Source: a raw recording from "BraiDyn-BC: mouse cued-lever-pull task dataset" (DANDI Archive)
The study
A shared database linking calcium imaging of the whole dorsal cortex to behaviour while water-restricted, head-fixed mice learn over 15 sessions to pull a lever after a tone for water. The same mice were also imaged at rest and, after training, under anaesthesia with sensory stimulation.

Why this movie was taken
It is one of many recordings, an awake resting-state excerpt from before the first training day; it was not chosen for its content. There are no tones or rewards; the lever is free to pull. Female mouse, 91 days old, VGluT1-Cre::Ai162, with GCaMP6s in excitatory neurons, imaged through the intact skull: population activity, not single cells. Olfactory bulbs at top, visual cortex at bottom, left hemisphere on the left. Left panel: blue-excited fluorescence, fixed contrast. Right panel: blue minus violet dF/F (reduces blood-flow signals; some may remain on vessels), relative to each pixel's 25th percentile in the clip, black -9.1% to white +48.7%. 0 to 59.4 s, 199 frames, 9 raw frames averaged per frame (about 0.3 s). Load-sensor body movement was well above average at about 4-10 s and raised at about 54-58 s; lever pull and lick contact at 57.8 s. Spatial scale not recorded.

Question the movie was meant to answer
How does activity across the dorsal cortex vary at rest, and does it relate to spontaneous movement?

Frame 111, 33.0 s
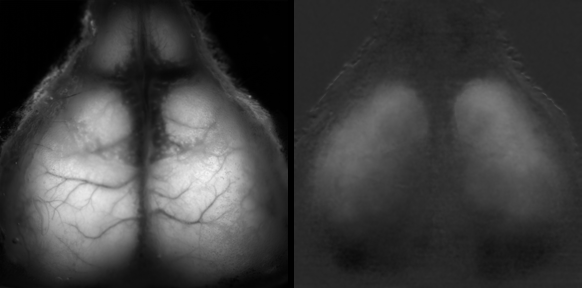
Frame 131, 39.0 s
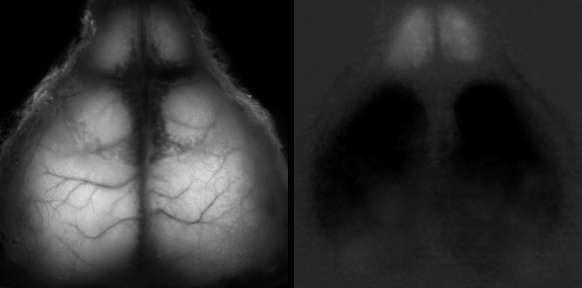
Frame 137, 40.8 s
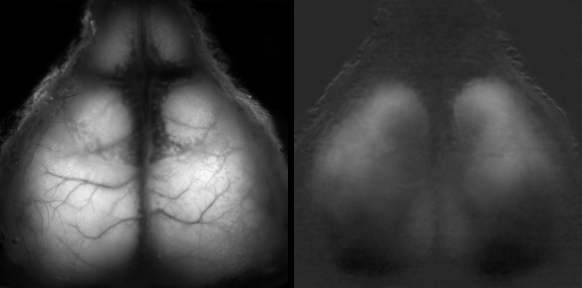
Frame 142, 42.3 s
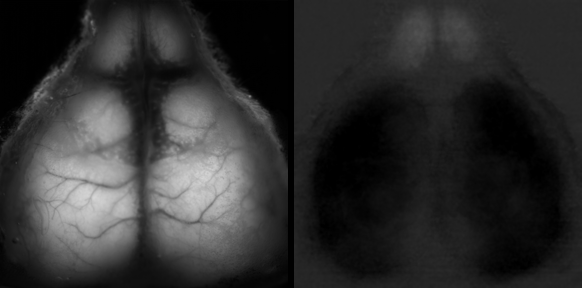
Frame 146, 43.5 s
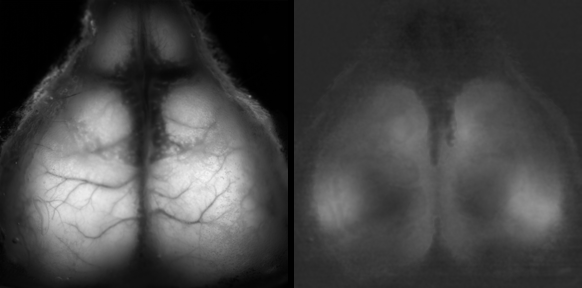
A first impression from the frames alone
Visual cortex is selectively and deeply silenced while frontal cortex is active, then rebounds within about a second or so. Seen: sharp, mirrored dark patches fill lateral visual cortex at 32.1, 40.5-40.8 and 52.5 s, and more weakly at 47.4 s, each time while frontal or barrel cortex is raised. At 40.5 s the adjoining medial strip, probably retrosplenial, is spared. By the notes, each trough is followed by posterior recruitment: limb, trunk and visual cortex at 33.6 s, visual at 41.1 s, medial visual at 48.0 s, near-global at 53.1 s. Inference: this could be a local visual down state ending in a rebound, or frontal-driven inhibition followed by release. The patches are too regional for an illumination change. Four cases do not establish a rule.

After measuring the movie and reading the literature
Visual cortex dips late, without special rebound
In a resting mouse the visual cortex was dim four times in a minute while the front of the cortex was bright; such moments are no commoner than chance overlap and no special rebound could be shown, and they look mostly like a phase of ordinary cortex-wide activity in which the back of the brain often recovers later than the front.

What could not be tested comes first: no membrane potential, spikes or pupil, and only one minute of a ten-minute recording. No mechanism is shown.

Seen: in 4 of 4 named episodes both visual cortices are dim while frontal or barrel cortex is raised. The sides move together (r = 0.99), the background is flat, and the pattern is in blue fluorescence alone.

The strength of the claim does not hold. Corrected V1 is about -6 to -8%, blue alone -2.2 to -5.4%; subtracted violet supplies the rest. Changing the violet slope changes the depth, and a slope fitted over the whole clip, with its movement bouts, nearly removes three troughs and reverses the fourth. In blue, troughs at 28.2 and 42.3 s are deeper and include frontal cortex. Medial sparing at the minimum is clear in one of four.

A special rebound is not shown. The rise after the four averages 1.65 sd in blue and 1.19 corrected, against 1.15 and 1.00 for random frames (p = 0.09, 0.32); without the last event, which precedes body movement, 1.21 and 0.69 (p = 0.44, 0.77). Four events give little power. A surrogate test on all eight blue V1 troughs did favour a rebound (p < 0.002), but not in corrected data or in blue in the other five movies.

My reading is a shared low with later visual recovery. At joint troughs the frontal minimum came first in 38 of 62 over six movies, visual first in 12, ties 12; in this movie 8, 2 and 3 of 13. Visual follows frontal by about 0.3 s in this movie, also without the four episodes. In three of four episodes most of the visual fall preceded the frontal rise.

Against this: at 40.5 s V1 fell a second time with frontal cortex already high; at 47.7 s it kept falling as frontal rose; frontal rises during 24 of 79 visual falls. In other movies only 7 of 16 opposed blue cases show the required order, and only 2 of 5 have a positive lag peak. So the reading covers many troughs, not all, and frontal inhibition is disfavoured rather than excluded.

Could processing have made it? Averaging nine raw frames cannot create regional opposition but limits order to 0.3 s, as does slow indicator decay. Subtraction, percentile baseline and display exaggerate depth. Excerpting leaves few events.

The source passages found do not report it. Nearest opened paper, PMC10991327, describes lag-driven antiphase regions in spontaneous mouse cortical calcium. What remains is a small new instance.

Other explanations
(a) Frontal activity inhibits visual cortex. Against: order in 3 of 4 episodes; positive zero-lag blue correlation in quiet data; opposed frames no commoner than shifts (9 blue, 8 corrected; 11.6 expected). For: V1 falls again at 33.0 and 40.5 s with frontal high, keeps falling at 47.7 s as frontal rises, and 24 of 79 falls show a frontal rise; r = -0.39 with visual leading by 0.6 s is not what inhibition predicts. No manipulation. Likelihood 0.1.
(b) Local visual low state, with or without rebound. For: regional, symmetric, in blue; eight blue V1 troughs together exceed a phase-randomised rebound null (p < 0.002). Against a rebound: corrected p = 0.12, no other movie in blue; named four p = 0.09 blue and 0.32 corrected. These four-event tests are weak: an extra 0.12 sd in blue would have reached 5%, so a rebound is unproven rather than excluded. Likelihood 0.2.
(c) Blood-flow or correction artefact as the whole. Against: blue alone shows the pattern in 4 of 4. For: a third to two-thirds of the depth is violet, and depth changes with the regression slope. Likelihood 0.07.
(d) Light, motion, drift: mirrored, regional, flat background. Likelihood 0.01.
(e) Eyelid, gaze or pupil change: untested, 0.02 left; no eye video in these files.

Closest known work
Nearest: PMC10991327 (opened, passages read). Wide-field calcium imaging in mouse cortex, including awake rest: a global standing wave (about 35% of signal) plus travelling waves; the main one has two regions in peak-to-valley antiphase attributed to time lag, recurring quasiperiodically. Same: opposed regions as phases of a lagged wave. Differs: VGLUT2 line, statistical decomposition, no event-by-event visual trough in the passages read. Left as new here: only a description of single episodes and a frontal-first order at 38 of 62 joint troughs in this dataset.

PMC5401891 (opened, passages read): voltage imaging from anaesthesia to awakening; somatosensory/motor-to-visual and reverse motifs. Same: anterior-to-visual direction. Differs: anaesthetised to waking, voltage.

PMC5883328 (opened, passages read): arousal depolarises then hyperpolarises V1. Differs: running and pupil, slower; not tested here.

Abstracts only: PMC5328594, PMC6829116.

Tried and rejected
Opposition as a rule: 7 corrected events vs 9.4 by circular shift in this movie; 10 vs 10.7 in blue; below the shift mean in all five others. Rebound stronger when frontal is high: blue 11.4 vs 11.6% in this movie but corrected 12.7 vs 10.4%; in blue higher with frontal high in three other movies (8.6 vs 4.2, 7.8 vs 5.4, 10.8 vs 7.6), lower in one (6.4 vs 10.6), no cases in one; no significance test was run on this. Lag as a product of the four picked episodes: rejected. Blood flow only: rejected from blue. Rebound with quiet-slope regression: 1.51 vs 1.11 random, p = 0.14. Random-frame tests were not matched for starting V1 level. My own earlier order figure for the 40.5 s episode was wrong and is withdrawn. ROIs set by hand from images and maps.

